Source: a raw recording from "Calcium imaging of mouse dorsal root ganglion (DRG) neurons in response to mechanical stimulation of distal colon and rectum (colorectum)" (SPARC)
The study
The authors remove mouse colorectum with its spinal nerves and T12 to S1 DRGs, keep them in warm Krebs solution, and image whole ganglia while stimulating the attached colorectum mechanically (distension, mucosal shear) and then chemically. The aim is to characterise the chemosensitivity of colorectal afferents and map where they lie among the ganglia.

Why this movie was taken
It is one of many recordings, collected to find neurons responding to colorectal stimuli; it was not chosen for what it shows and may be uneventful. It films the L2 DRG of a male, 18.7 weeks, zymosan group (treatment not described). VGLUT2 sensory neurons express GCaMP6f (brighter when calcium rises); only a small share of a ganglion's neurons serve the colon. The stimulus, inferred from the file name, is probably graded distension, 15 to 60 mmHg; onset times are not recorded. Top: widefield fluorescence, reduced in size. Bottom: same field, aligned, showing local rise over baseline relative to surroundings (black none, white 4%), lightly smoothed; it hides field-wide changes, and movement, focus shifts or debris can light it up. 175 frames, one in 12 of 2100, so brief events can be missed; no time stamps (complete recordings of this series last about 30 to 35 s). Scale unknown.

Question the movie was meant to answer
Do any neurons in this ganglion change fluorescence during the recording, and if so where and when?

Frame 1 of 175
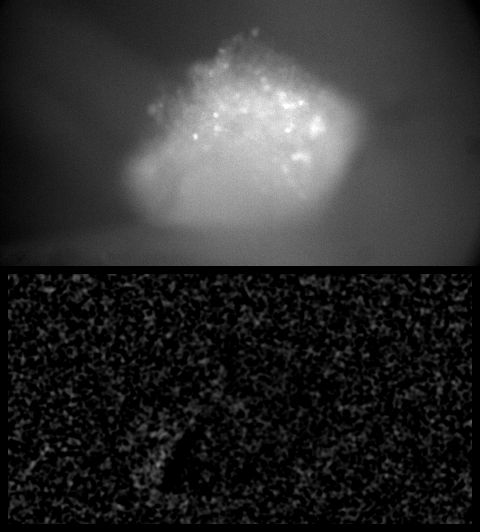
The L2 ganglion holds the cell bodies of sensory neurons, each sending one axon branch to the periphery and another to the spinal cord. In colonic afferents, wall stretch opens mechanically gated channels at endings in the gut. Spikes travel up the nerve and, where they invade the soma, open voltage-gated calcium channels; GCaMP6f in VGLUT2 neurons then brightens within a fraction of a second and fades more slowly. The probable distension therefore tests which few somata are wired to the stretched colorectum. Zymosan is used elsewhere to sensitise colonic afferents, but one recording cannot show that here.

At the start, the ganglion appears to be at rest. Rounded somata are resolved across one side and along its margin, while the opposite part glows diffusely, probably from axons and out-of-focus cells. A few somata stand out, but steady brightness may reflect more indicator, higher resting calcium or better focus, and is not evidence of firing. No soma-sized spot rises above the grain in the change map. The faint rise beside a dark band along one flank spans many cell widths, and this pairing suggests slight tissue movement or a passing shadow more than neurons firing together.

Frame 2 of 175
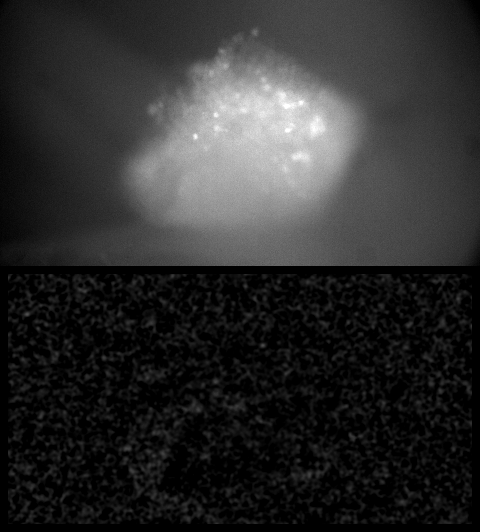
The ganglion's neurons still appear to be at rest: no soma-sized rise stands out from the grain of the change map, and the brightest somata keep the same glow. This is what sensory somata would show before a stimulus reaches their endings, since most DRG neurons have little spontaneous firing in other work. It could also mean that the colon is already being stretched but few or none of the visible cells serve it, because onset is unknown.

The broad faint rise along one flank has weakened together with its neighbouring dark band. Calcium cleared from a group of firing neurons would explain the fading rise, but not the matching recovery beside it, so the pair more likely came from a small tissue shift or shadow that is now settling. If the recording lasts about 30 to 35 s, this took roughly 0.2 s, probably quick for somatic calcium to clear after a burst.

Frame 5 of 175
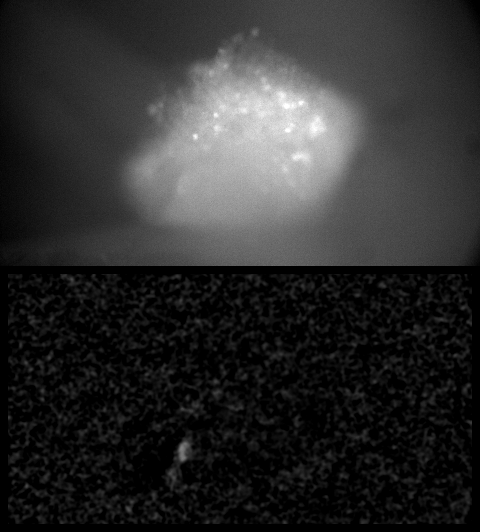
The L2 neurons still give no convincing calcium response, although one local rise has appeared in the diffusely glowing part of the ganglion, near the flank. It emerges and strengthens over probably about half a second, a pace GCaMP6f could follow if spikes were invading a soma there. Its form argues against that: the patch is elongated, larger than the somata resolved elsewhere, and trails a fainter tail along the edge of a dark band, while the tissue on the flank side of it dims. No rounded cell body comes into view beneath it.

A fold, or something lying over the ganglion, is more likely shifting toward the flank, uncovering fluorescent tissue on one side and shading it on the other. A deep, out-of-focus neuron remains possible. The earlier idea that this disturbance was settling now looks wrong, as it is continuing. The bright somata elsewhere hold steady, so no stimulus-driven recruitment of colonic afferents is evident.

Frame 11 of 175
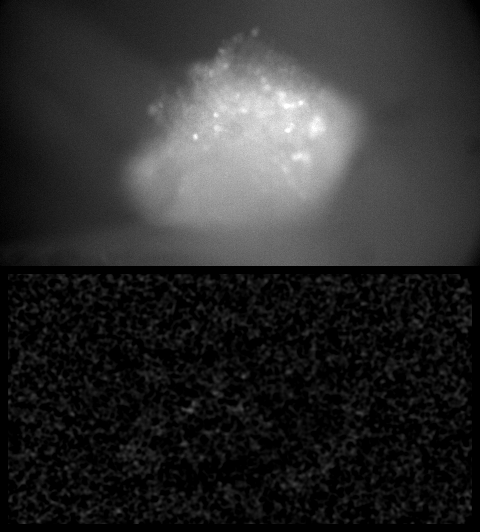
The L2 neurons still show no stimulus-driven response, and the one local rise is disappearing. The elongated patch holds its strength for about two more frames, drops sharply within one, then lingers as a faint remnant before merging with the grain. That is under a second if the recording lasts 30 to 35 s, a decay GCaMP6f could follow after a short burst, so timing alone does not exclude calcium clearing from a deep neuron. But the dimmed tissue on its flank side recovers as the patch fades, which favours a fold or overlying layer moving and returning; the earlier picture of a steady shift toward the flank should become a brief, reversible displacement. The ganglion as a whole holds still, so this movement is local, and its cause is not visible.

A faint crescent persists beside one of the brightest somata. A soma filling with calcium should brighten across its body. This rim lies on a faint ring that an L6 recording from another animal shows at the same place in the image, so it is most likely a speck on the optics and not a cell. No colonic afferent can be identified yet.

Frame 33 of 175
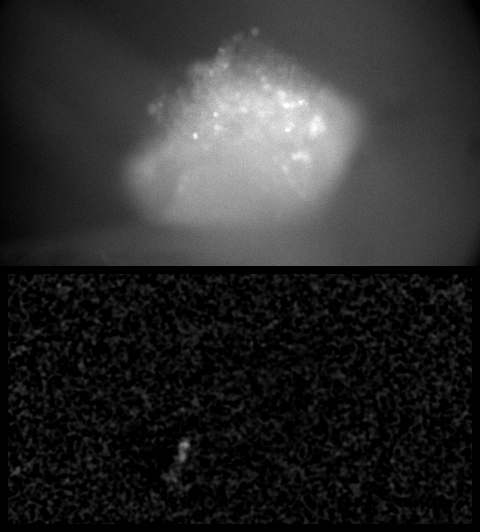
The L2 neurons still show no soma-sized response, but the whole ganglion, still until now, begins to move. From frame 29 it creeps in one direction and by frame 33 has shifted by about a twentieth of a soma's width. Calcium cannot displace tissue, so something is pulling or pushing the ganglion; the probable first pressure step in the colon, acting through the attached nerve, is one candidate. Other distension recordings of this series also begin to shift at about this frame, which favours it, although no pressure record is available.

The edge near the flank moves as well. It shows a weak patch at about frame 20, a small spot at frame 25, then a broad flank rise beside a dimmed strip as the shift begins. By now that strip has reversed into a bright elongated patch, within under a second if the recording lasts 30 to 35 s. A deep firing neuron would brighten and fade; it would hardly dim below rest and then brighten in place as its neighbours did the opposite. A fold or overlying layer sliding back and forth fits better, and since it also moved before the ganglion did, the pull cannot be its only cause. The bright somata hold their glow.

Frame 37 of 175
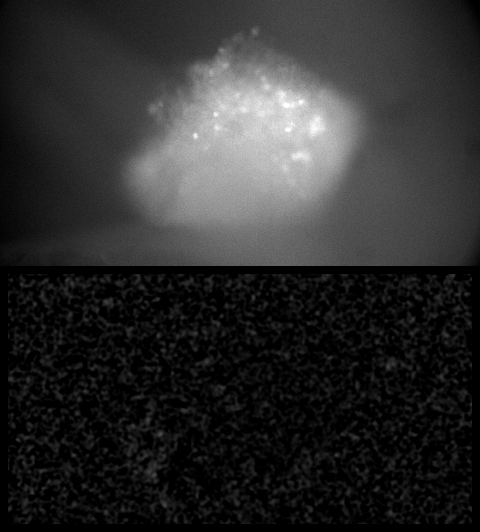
The L2 neurons remain without a detectable response while the ganglion holds its slightly shifted position, and the edge near the flank has swung back past its resting position. The elongated patch holds for about one frame, thins along its length, and is lost in the grain within about two. A broad faint rise then returns over the flank, while the strip where the patch had been becomes darker than its surroundings. If the recording lasts 30 to 35 s, this takes roughly 0.7 s.

Calcium clearing from a deep neuron could account for the fade, but not for the dimming that follows or the opposite change beside it. A brightness boundary moving to and fro does so more simply. The swing occurs with the ganglion steady, so the edge does not just follow the whole tissue; pulsing bath flow or a small continuing tug could add to it, though neither is seen directly. If the ganglion's shift does mark a weak first stretch of the colon, no visible soma has answered it so far. The bright somata keep their glow, though weak or deep responses could be missed.

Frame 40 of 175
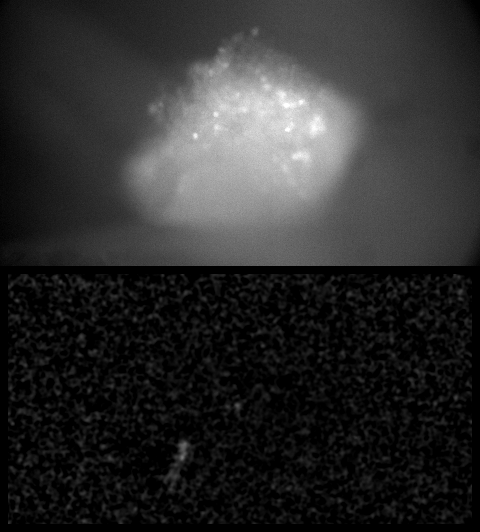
The edge near the flank has swung back again, and one faint, soma-sized rise has now appeared among the L2 neurons. The flank rise and its dark neighbour vanish within a frame. The elongated patch then returns in one more frame and holds, roughly 0.4 s for the reversal if the recording lasts 30 to 35 s. A repeatedly firing neuron would also light the same place, but the elongated outline and preceding dimming still favour moving tissue. The patch returns much sooner than after its first appearance, which argues against a steady rhythm such as regular pump pulses.

The compact rise lies mid-ganglion, where resolved somata give way to diffuse glow, and stays in place for three frames. That persistence is what GCaMP6f would show after a few spikes invaded a soma. However, it barely exceeds the grain, no distinct cell brightens beneath it, and it coincides with the edge movement, so it is only a candidate.

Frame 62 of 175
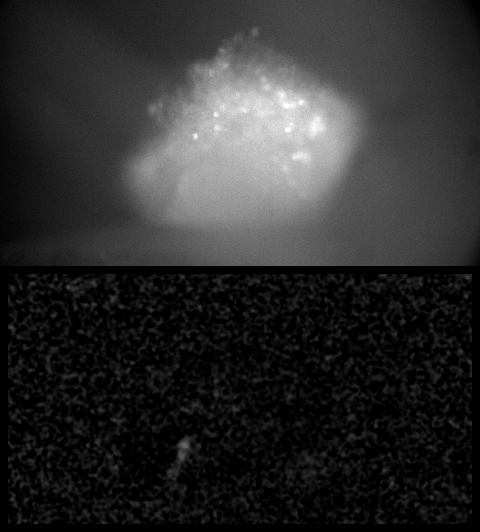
The ganglion slips back most of the way to its starting position at about frames 52 to 54, after being displaced for some 24 frames, and is starting to shift again by frame 62. That is 4 to 5 s if the recording lasts 30 to 35 s. Published experiments with this preparation hold each distension pressure for 5 s [PMC6513768], so the shift probably marks the first, weakest pressure step and the new movement the second. No soma brightens clearly with the first step.

The elongated patch near the flank fades to nothing over about seven frames, returns by frame 51, weakens, then strengthens again, always in the same place. A neuron firing in bursts could do this, but no soma appears beneath it, so a shifting fold remains likelier. The crescent near the bright soma reappears as the ganglion returns, as a mark fixed on the optics would, and a broad, faint rise develops toward the opposite flank.

The compact mid-ganglion candidate persists weakly when the patch is absent, peaks at about 1.5% at frame 55, and is nearly lost now. It began over a second after the shift and outlasted it by about 1.5 s, so it follows neither the step nor the patch closely; a weakly active deep soma and a small focus change both remain possible.

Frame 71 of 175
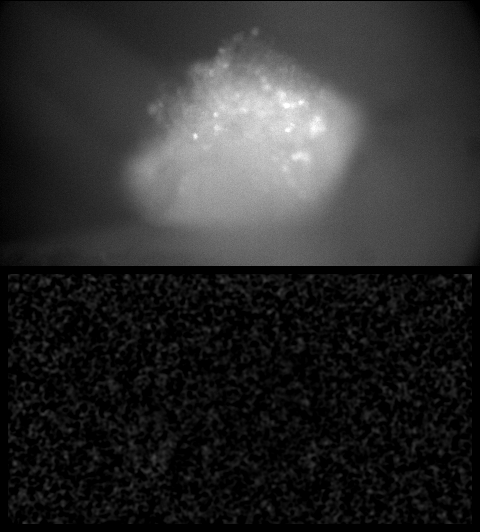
The ganglion moves further than before: since frame 62 it has crept to about twice its first displacement, a gradual onset of 1.5 s or so if the recording lasts 30 to 35 s. A stronger second pressure step pulling through the attached nerve would explain the larger shift. Even so, the L2 neurons show no soma-filling calcium rise.

The edge near the flank goes through another back-and-forth cycle as this happens. The elongated patch fades out by frame 67, returns within one frame in the same place and shape, and is gone again by frame 71, leaving a faint, diffuse rise on its flank side. GCaMP6f in a bursting neuron could follow the last loss, about 0.4 s, but the patch coincides with a boundary visible in the ganglion's glow, where a slight shift of a fold or overlying layer would exchange bright for dim.

The broad rise toward the opposite flank fades with the patch but does not clearly return with it, so the two need not share one movement. The compact mid-ganglion candidate is now lost in the grain, so it does not respond to the probable second step. The brightest somata hold their glow, and no colonic afferent is identified.

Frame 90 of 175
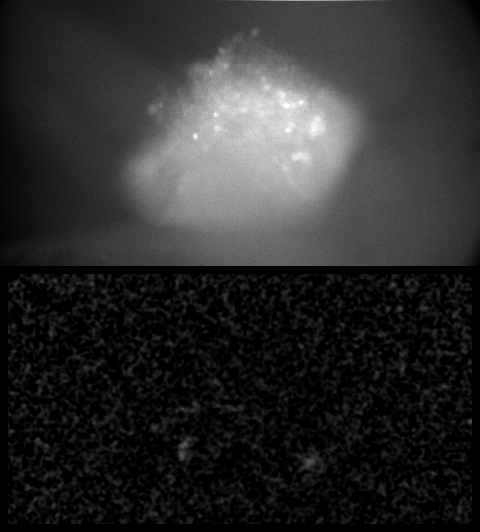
The ganglion stays displaced until frame 85, then returns within about three frames, again after some 24 frames, or 4 to 5 s if the recording lasts 30 to 35 s. The matching duration and larger size strengthen the reading that these shifts mark graded pressure steps. No resolved soma brightens during the second one.

The edge near the flank follows this movement more closely than the first. It stays in its flank-bright, strip-dark state from about frame 71 to 85, weakening in the middle, and reverses to the elongated patch by frame 90, once the ganglion has returned. A deep neuron would not stay dim through one tissue position and brighten with the other; a fold shifted by the same pull would.

A second local rise has appeared toward the opposite flank, below the bright somata, at frames 85 to 86 as the ganglion slips back, and it persists at frame 90. A deep soma receiving a few spikes could do this. However, no rounded cell brightens beneath it, it lies beside an oblique line of bright tissue, and its start coincides with movement and not with the start of stretch, so a change of tissue edge or focus is likelier. The brightest somata hold steady.

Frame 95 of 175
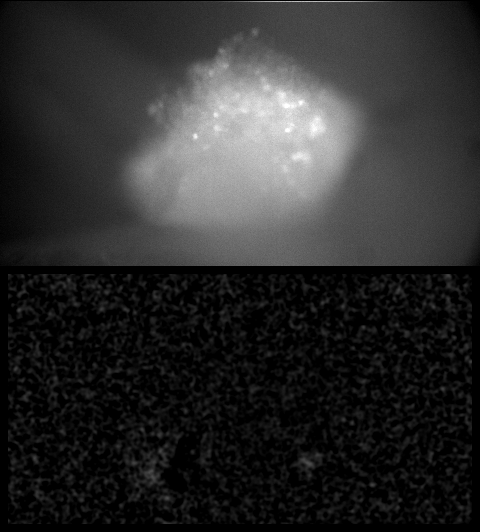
The ganglion starts to move for a third time at frame 94, about 32 frames after its second departure, while the L2 neurons still show no clear calcium response. If the recording lasts 30 to 35 s, the shifts therefore begin about 6 s apart, as a programmed series of pressure steps would.

The edge near the flank turns over at the same moment. The elongated patch lengthens and strengthens through frame 93, nearly vanishes in the next frame, and by frame 95 has become a dark strip beside a broad flank rise, about 0.4 s for the reversal. A faint arc running from the patch toward mid-ganglion comes and goes with the patch, as if a longer tissue boundary were shifting. A firing soma would explain neither this arc nor the dimming, and the shared timing suggests that the pull on the ganglion also moves this edge.

The compact rise toward the opposite flank holds through the whole swing, now about 1.5 s. That separates it from the first edge and keeps a deep, repeatedly spiking soma possible. Yet it was present before this shift began, spreads slightly rather than resolving into a round cell, and lies by the oblique boundary, so a local shift or focus change remains at least as likely. The brightest somata hold steady.

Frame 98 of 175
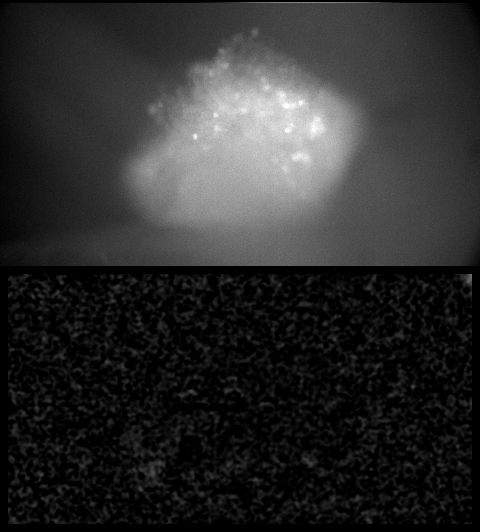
The ganglion is pulled further than in either earlier shift, reaching about a quarter of a soma's width by frames 97 to 98, within under a second if the recording lasts 30 to 35 s. This fits a third, stronger pressure step, yet the L2 neurons still show no clear calcium response to it. Published recordings from lumbosacral ganglia count a colonic response as a rise of at least 3% within 200 ms [PMC6513768]; no resolved soma does this here.

The flank rise strengthens at frame 96, with the dark strip sharpening beside it, then both weaken by frame 98. At the same time thin crescents appear mid-ganglion, above a dim band, without any cell body filling in. They arise as the image is shifted to follow the tissue, so marks fixed on the optics explain them better than calcium entry.

The compact rise toward the opposite flank weakens but is still present after about 2 s. Somatic GCaMP6f usually recovers within 1 to 2 s of a spike [PMC6513768], so a deep soma would have to keep firing. No cell was ever resolved there, and the rise began before this step, so it remains only a weak candidate.

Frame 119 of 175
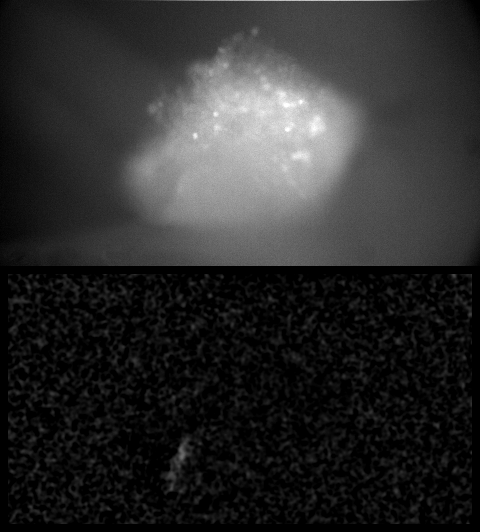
The L2 neurons show no soma-filling calcium rise through the whole of the third shift, which reaches about a third of a soma's width, holds, and then snaps back at frames 118 to 119. It lasts some 24 frames, as the earlier two did, or 4 to 5 s if the recording takes 30 to 35 s. Somata across the ganglion move together by nearly the same amount, so the tissue is carried almost rigidly, as by a pull at its roots or nerve.

The flank edge stays mostly in its dark-strip state while the ganglion is displaced. The flank rise dips at frame 101 and returns by frame 105, so its weakening at frame 98 was only a brief pause. The dark strip widens into a dim area bordered by a faint arc, then gives way to the familiar elongated patch at frames 118 to 119, as the pull ends. The edge therefore partly follows the same force.

The mid-ganglion crescents last as long as the displacement and go with it. Calcium in active somata could last that long, but it would fill the cell bodies; specks on the optics, seen in an image moved to follow the tissue, explain the timing better. The compact rise toward the opposite flank sinks into the grain at about frame 107, about 4 s after it began and while the ganglion is still displaced.

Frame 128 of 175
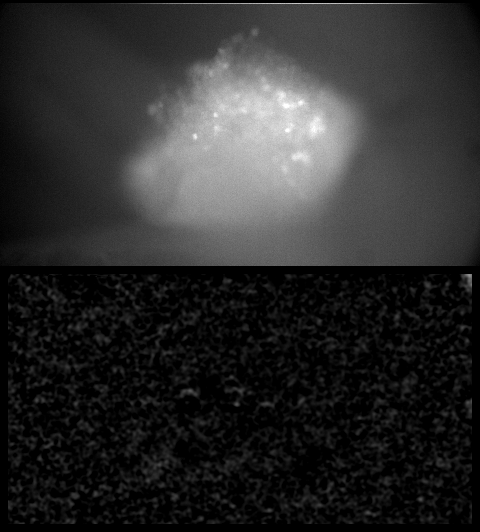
The ganglion begins a fourth shift at frame 126 to 127, some 32 frames after the third, and has already moved as far as the third by frame 128. The L2 neurons still show no clear calcium response. The regular spacing and growing size make a programmed series of colonic pressures the likeliest driver, although no pressure trace confirms it.

The elongated patch peaks at frame 121, is gone by 123, returns at 125 to 126 and fades as the new shift starts, leaving a faint flank rise. If the recording lasts 30 to 35 s, this spans under 2 s. The mid-ganglion crescents reappear with the displacement. One lies near a bright, well-resolved soma, with darkness just below it; calcium entry would fill that soma, so the paired rim reports a fixed speck against moving tissue.

A faint compact rise of about 1% returns at the place of the earlier mid-ganglion candidate from about frame 119, while the ganglion is back near rest, and a small spot is still there beside the new crescents. It stays with the tissue as the ganglion moves, so a weakly active deep soma is not excluded. But it appears between the probable pressure steps, and one of the fixed rings overlaps it, so it is not evidence of a response to distension.

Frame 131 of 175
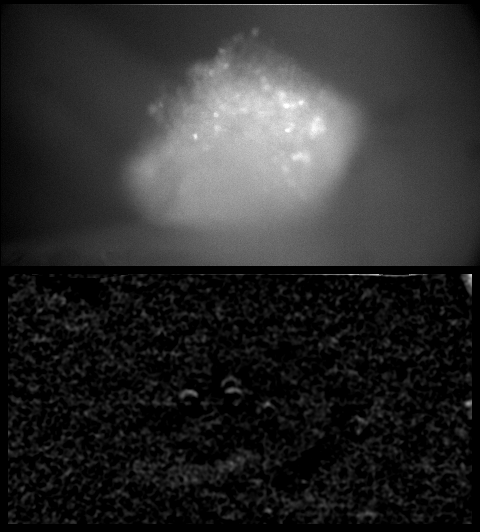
The ganglion reaches its largest displacement, about half a soma's width, by frames 130 to 131 and stays there. The rise takes about 0.8 s if the recording lasts 30 to 35 s. If the shifts track graded pressures, this is the strongest, and in other work distension above about 25 mmHg is noxious and recruits high-threshold afferents as well as low-threshold ones [PMC6513768]. Still, no resolved L2 soma fills with calcium, and the brightest keep their places and glow.

The mid-ganglion crescents sharpen within one frame and then hold. They do not outline somata: they are wider than the small bright cell nearby, share one orientation, and the brightest cells have none. An L6 ganglion from another animal, when it shifts, shows the same rings at the same positions in the image, so they are specks on the optics and report only tissue movement.

The flank rise gives way to a faint band across the diffusely glowing tissue, beside an oblique dim zone. Both span many cell widths, so tissue moving through uneven light fits better than scattered colonic afferents firing together.

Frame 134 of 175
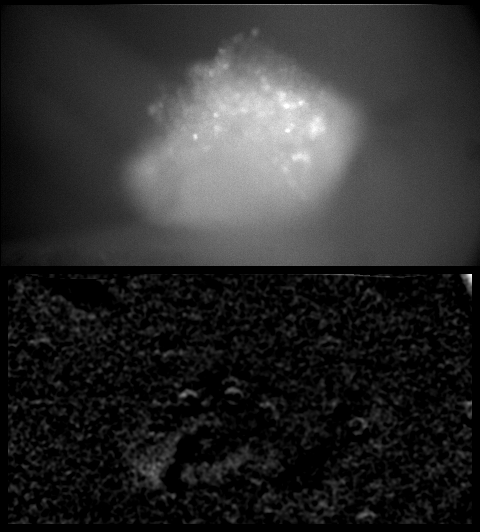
The L2 neurons still show no soma-filling calcium rise; the edge near the flank has swung back to its flank-bright state while the ganglion stays displaced. Little changes until frame 133, when the flank begins to brighten. By frame 134 a dark, curving strip has sharpened beside it, within about 0.4 s if the recording lasts 30 to 35 s. The faint band across the diffuse tissue remains on the strip's far side, so the strip now cuts between two brighter areas. Firing axons or deep somata could brighten either area, but would not carve a dark boundary between them; a shifting fold or overlying layer could. Because the ganglion's position hardly changes meanwhile, this swing is the edge's own.

The mid-ganglion crescents weaken slightly as the displacement eases by less than a tenth; its direction does not change. Similar arcs lie beyond the ganglion, where no neurons are visible, as expected of specks on the optics. A small hollow ring at the opposite margin has no resolved cell beneath it and probably belongs with them. The brightest somata hold their glow, so no colonic afferent is identified.

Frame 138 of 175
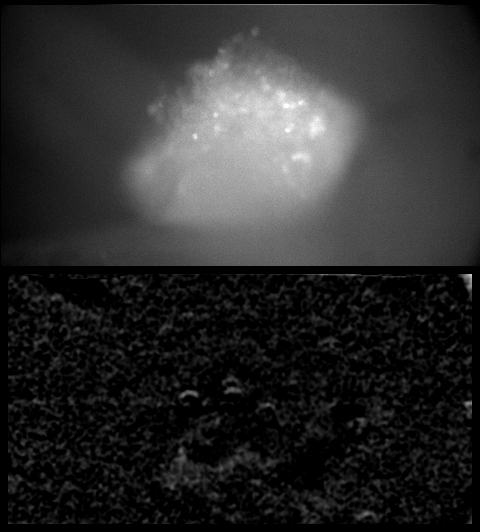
The L2 neurons still show no soma-filling calcium rise; the edge near the flank reverses again while the ganglion stays displaced. The flank rise weakens and the dark strip beside it fills in by frame 136, both are almost level with their surroundings at 137, and by 138 a patch with a small brighter tip lights where the strip had been, about 0.7 s in all if the recording lasts 30 to 35 s. Calcium clearing from flank neurons could explain the first fade, but a boundary gliding through its resting position explains the whole sequence more simply. The tip has no resolved cell beneath it, so it is probably part of that edge.

The mid-ganglion crescents persist, slightly sharper, throughout this reversal. During the two previous shifts the edge stayed mostly in its dark-strip state until the ganglion returned; here it reverses with the pull still on. The edge is therefore only partly driven by the force that moves the ganglion. The brightest somata hold their glow, so no colonic afferent is identified.

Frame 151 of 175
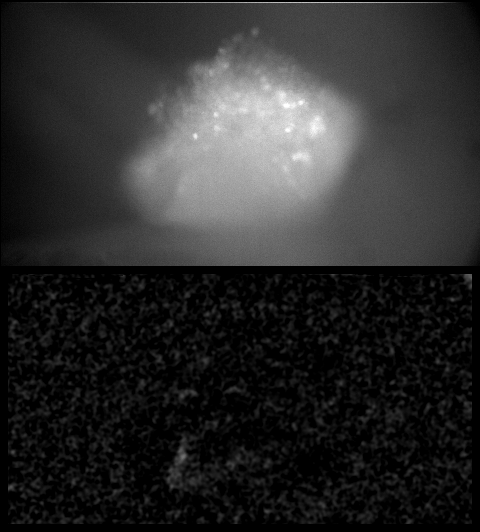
The ganglion stays at its largest displacement until frame 150 and then snaps most of the way back, halfway within a single frame. It was displaced for about 25 frames, 4 to 5 s if the recording lasts 30 to 35 s, matching the other three shifts. Four shifts of equal length, equal spacing and increasing size are what four rising pressure steps of 5 s [PMC6513768] would produce, and no resolved L2 soma filled with calcium during this last one.

The mid-ganglion crescents have nearly gone by frame 151, together with the dim wedge beyond the ganglion, where no neurons are visible, and most of the oblique dim zone in the diffuse tissue. Calcium clearing could not erase features outside the tissue, so their shared ending supports movement against fixed specks and uneven light. The faint band across the diffuse tissue weakens with them, so it says nothing secure about the flank boundary.

The elongated patch strengthens by frame 140, is largely lost by 145 while the ganglion is still displaced, and reappears at 151 as the pull ends. It can thus move alone as well as with the ganglion, and a locally moving fold remains likelier than a bursting deep neuron. The brightest somata hold their glow.

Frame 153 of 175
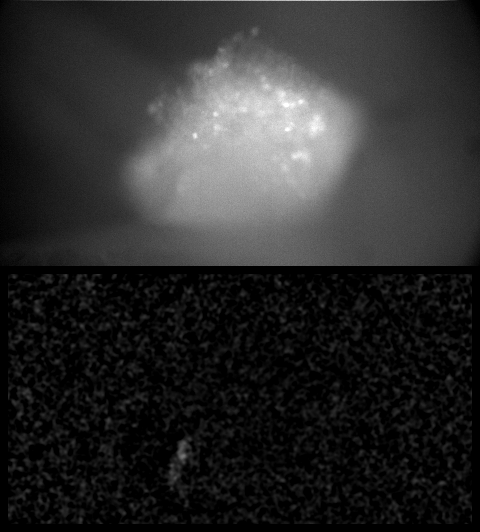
The L2 neurons still show no soma-filling calcium rise, and with the ganglion back near its starting position, only the edge near the flank remains active. The last mid-ganglion crescents and the faint band across the diffuse tissue are gone by frame 152, completing the loss that began as the ganglion returned. The elongated patch instead sharpens at frame 152, with dimmer tissue on its flank side, then narrows and weakens slightly by frame 153, all within about 0.4 s if the recording lasts 30 to 35 s. Because it outlasts the displacement, it must come from something local. A deep neuron firing again could brighten here, but the familiar elongated outline and dim neighbour still favour a shifting fold or overlying layer. The patch has now appeared within a few frames of the end of each shift, so release of the pull probably lets the edge slide back toward the flank.

No compact rise accompanies the patch mid-ganglion, so that candidate does not simply follow release. The brightest somata hold their glow.

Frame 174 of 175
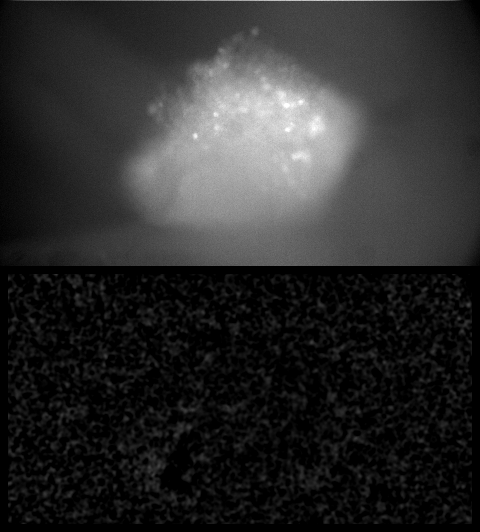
Among the resolved somata toward the ganglion's margin, one compact, soma-sized rise appears at frame 156, peaks at about 2% at frame 157 and is gone by 159. It is the strongest local rise away from the edges and specks. Its timing argues against a stretch response: it comes about a second after the ganglion has returned from its largest shift, and lasts only about half a second if the recording takes 30 to 35 s. In published recordings from this preparation a spike usually raises somatic GCaMP6f by more than 3%, with recovery over 1 to 2 s [PMC6513768]. A weak or partly hidden neuron is not excluded, but no distinct cell brightens beneath it, only a fainter flicker follows beside it at about frame 167, and drifting debris or chance noise would explain it as well.

The flank edge makes another swing while the ganglion barely moves. The elongated patch strengthens by frame 160 as its flank side dims, stays bright with a brief dip through 167, weakens by 171, and by 174 has become a dark strip beside a faint flank rise. This again favours a moving fold over a firing neuron.

The brightest somata hold their glow. No colonic afferent is confirmed, though brief, weak or deep responses could have been missed.

